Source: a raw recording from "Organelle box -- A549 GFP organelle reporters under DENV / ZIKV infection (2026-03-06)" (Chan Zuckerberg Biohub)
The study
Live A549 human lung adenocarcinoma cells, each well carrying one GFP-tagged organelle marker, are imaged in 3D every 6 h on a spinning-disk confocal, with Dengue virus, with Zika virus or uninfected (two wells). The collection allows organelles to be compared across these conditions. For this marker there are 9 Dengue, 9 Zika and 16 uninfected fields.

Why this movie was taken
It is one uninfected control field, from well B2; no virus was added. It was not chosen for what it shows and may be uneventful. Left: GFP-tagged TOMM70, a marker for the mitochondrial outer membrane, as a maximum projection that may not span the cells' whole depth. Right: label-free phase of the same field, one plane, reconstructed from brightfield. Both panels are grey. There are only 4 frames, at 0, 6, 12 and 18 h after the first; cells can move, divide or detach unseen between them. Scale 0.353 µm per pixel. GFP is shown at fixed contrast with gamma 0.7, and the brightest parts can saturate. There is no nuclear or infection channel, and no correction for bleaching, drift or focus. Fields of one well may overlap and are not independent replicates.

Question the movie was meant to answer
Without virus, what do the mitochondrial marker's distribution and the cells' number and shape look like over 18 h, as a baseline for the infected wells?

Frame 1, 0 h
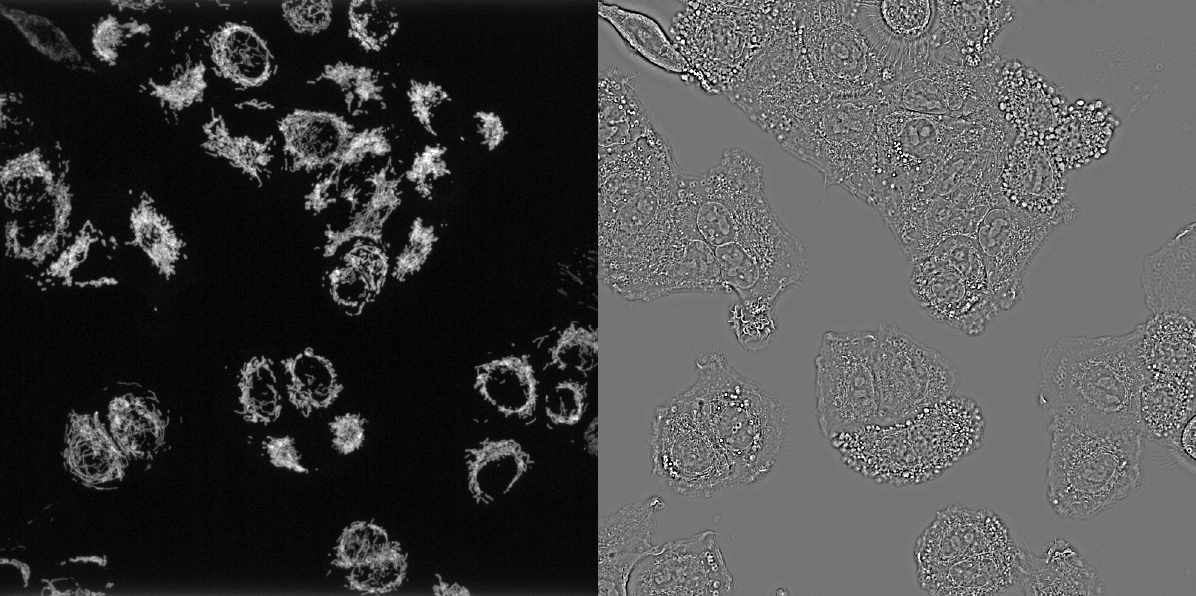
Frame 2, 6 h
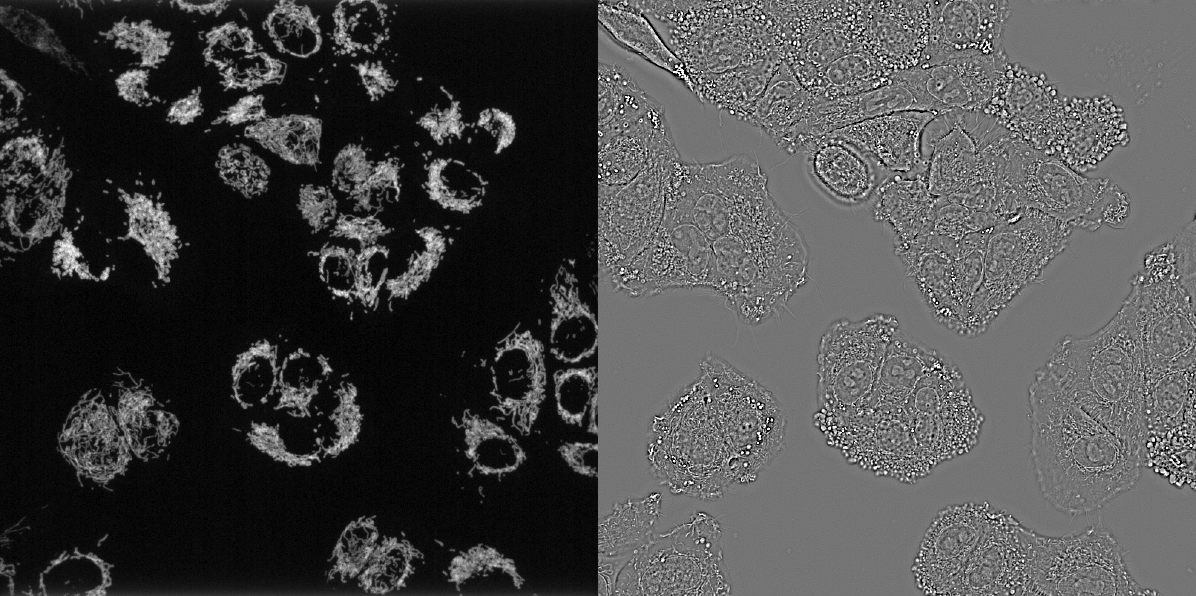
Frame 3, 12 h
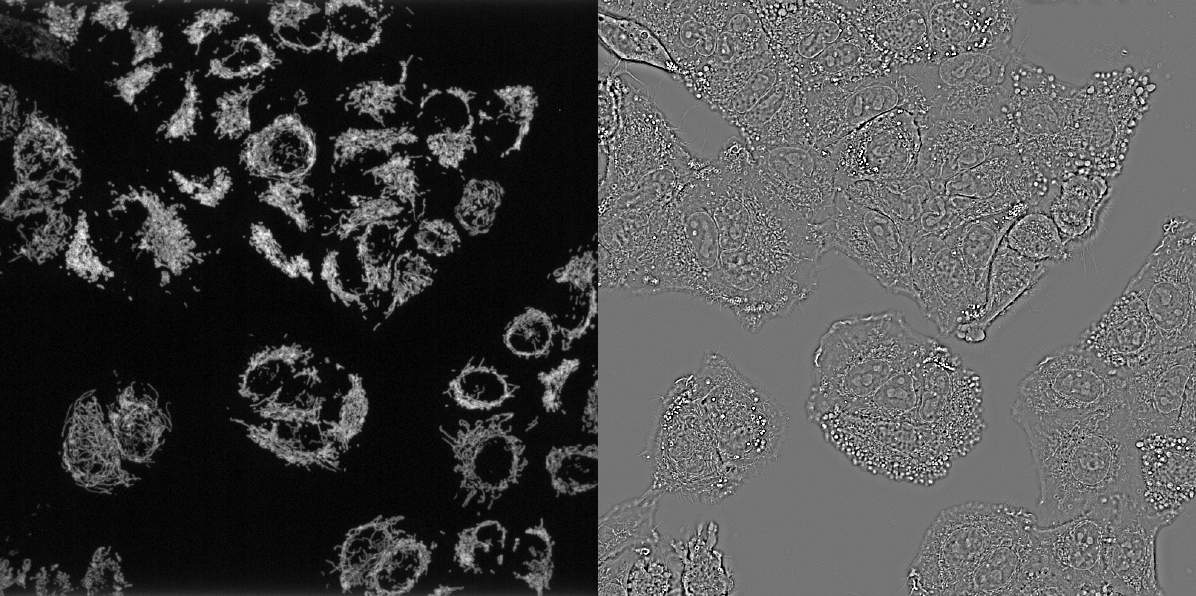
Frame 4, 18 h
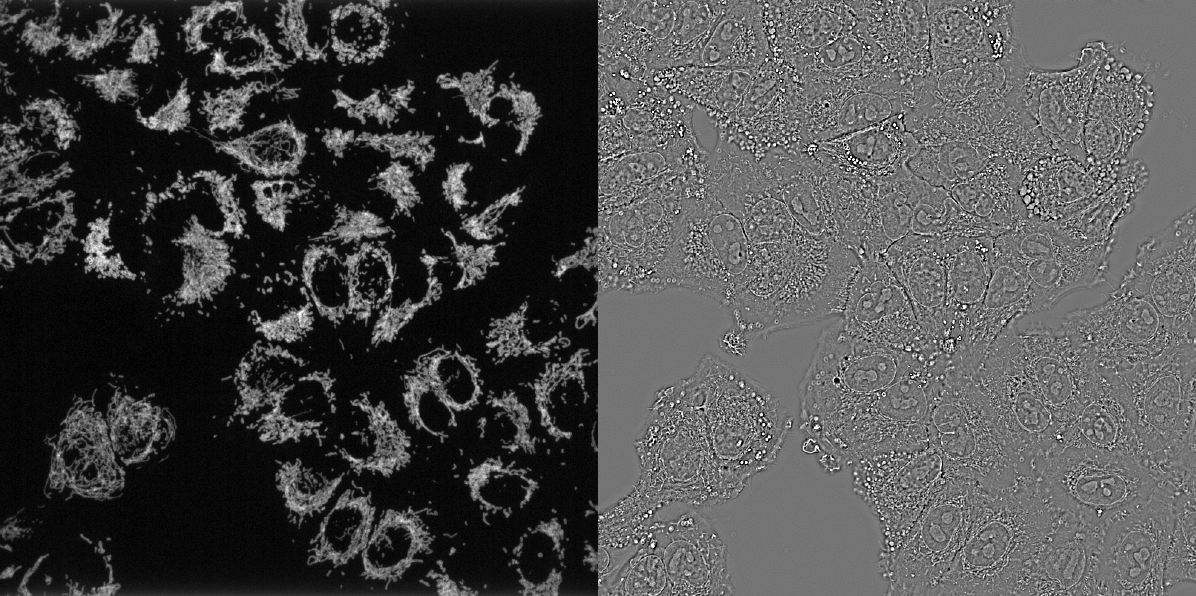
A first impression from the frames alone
A long-thread mitochondrial network persists for 18 h in a pair that shows no division and barely spreads. In all four frames the TOMM70 label in this pair shows long, curved, separate filaments that pass over the nuclear region as a basket. Most neighbours have rings, caps or short rods. The pair stays two-lobed, keeps its place and does not enlarge its territory much, although free substrate adjoins it and cell cover elsewhere rises. In other systems, stress-induced hyperfusion and G1/S arrest go with elongated mitochondria. The pair may therefore be a slow-cycling or arrested state, or one binucleate cell. The stable form is seen; the cause is a guess. It also shows that elongation alone cannot be read as a dengue effect.

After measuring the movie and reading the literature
Long-thread mitochondria in an ordinary undivided cell pair
In an uninfected dish, one pair of lung-cancer cells kept moderately long, thread-like mitochondria over their nuclei for 18 hours without dividing, but thread-rich cells occur in other fields and neighbouring cells also stayed undivided, so nothing here shows a growth arrest.

The key tests for an arrested state, a cell-cycle marker and division rates against thread length across many cells, could not be run. What follows concerns one pair in one uninfected field.

The first reader saw two adjoining lobes beside bare substrate whose mitochondria looked like long threads for 18 h. The picture holds in 4 of 4 frames: thin curved filaments cross both nuclear regions, and a mitochondria-free seam separates the lobes. Label covers 78-100% of a disc over each nucleus, against 1-53% in four hand-picked ring-like neighbours. No division appears, and the footprint grows about 5% in 12 h while field cover rises from 59% to 85%. Mitochondrial area does expand, by 36%. Filaments rearrange between frames, so the cells are alive.

The elongation is modest. Mean traced length is 3.6-4.1 µm in the pair and 3.2-3.6 µm in the rest of the field; the intervals overlap in 4 of 4 frames. The pair ranks at the 62nd-80th percentile of 403 territories in six movies. It is also dimmer than the rest of the field, and dimmer territories trace slightly longer. What strikes the eye is mainly the basket over the nucleus, which a maximum projection of limited depth can exaggerate or hide. The phase plane crosses mitochondria-like texture over these nuclei but nucleoli in many neighbours, which suggests a difference in cell thickness; this is inference.

Arrest is not supported. Two neighbouring groups were followed: the four-cell cluster also does not divide in 18 h, nor does the lower two-cell group to 12 h and probably 18 h. Many cells with a one-day cycle would not divide in this window (general knowledge). A thread-rich cell in uninfected2_6 probably divides between 6 and 12 h, and both products keep threads; no mitosis was caught. Evidence the other way should be weighed too: of four thread-rich units followed, including this pair, only one probably divided, and one of the others looks binucleate. Nor are threads always stable: a cell in DENV_5 turned to rods within 6 h.

Two adjoining cells, perhaps sisters, is the likeliest reading; a single binucleate cell remains possible, since there is no membrane label.

Thread-rich cells were seen by eye in 5 of 5 other movies, three of them uninfected, so long threads in one cell are not evidence of dengue. The record says nothing on this and has no paper. Heterogeneous mitochondria in untreated A549 are published (PMC7993880); only one 18-h example is added.

Verdict: real, stable over four frames and unexceptional; its cause is untested.

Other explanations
Competing:
1. One binucleate cell, about 20%. For: two nuclei stay in one outline for 18 h. Against: mitochondria-free seam in 4 of 4 frames, with dark or bright gaps near the ends of the line between the lobes in phase; a binucleate-looking cell in uninfected1_6 shares one network without such a seam. No membrane label to decide.
2. Slow-cycling or arrested state with hyperfused mitochondria, about 10%. For: no division, threads kept, 3 of 4 followed thread-rich units undivided. Against: modest elongation; two neighbouring groups with other layouts were undivided too; one probable division of a thread-rich cell. 18 h cannot show arrest. Mechanism untested.
Contributing, can coexist:
3. Projection or depth, about 50%: the maximum projection may omit part of the depth and flattens overlapping threads; the phase plane cuts this pair differently from many neighbours. It could produce the basket/ring contrast. It would not readily produce separate curved threads at the rim.
4. Lower reporter level making threads look separate, about 25%: Spearman -0.25; the pair is dimmer than the rest in 4 of 4 frames.
Rejected: repeated frames or dead cells; filaments and droplets rearrange in every frame.

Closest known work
Nearest opened: PMC7993880 (passages read). A549 under normal culture have strikingly heterogeneous mitochondria, with predominantly tubular, interconnected networks in RPMI and more fragmented ones in DMEM; swollen mitochondria persist over 4 h of live imaging. Same: cell line, no treatment, heterogeneity. Differs: about swollen bulbs and within-cell variation; no 18-h following of whole networks, no division. What is left as new is one 18-h example with four time points.
PMC4696832 (passages read): dengue impairs mitochondrial fusion in A549 by mitofusin cleavage. Same: cell line. Differs: virus effect.
PMC13336329 (opening only): review of stress-induced hyperfusion, the mechanism invoked and untested here.
PMC8595210 (opening only): mitochondria fragment in mitosis.
PMC2710990 (hyperfused state at G1-S): not in the open collection, recalled and unchecked. The report of dengue-induced elongation was searched for and not found.

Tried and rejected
First branch-length measure returned too few branches in dense networks and missed the pair in frames 3-4; in frames 1-2 its four lobe values ranged from the 46th to the 93rd percentile. Replaced by tracing through crossings. Frame-4 footprint of 2,614 µm² included background; re-measured. The frame 3-4 shift of 83,121 px was implausible and not used, so drift is not well measured. My first draft called three outside cells persistent; one (DENV_5) is not, and this is corrected. One Dengue and one Zika field were opened, so no infected-versus-uninfected comparison is claimed.

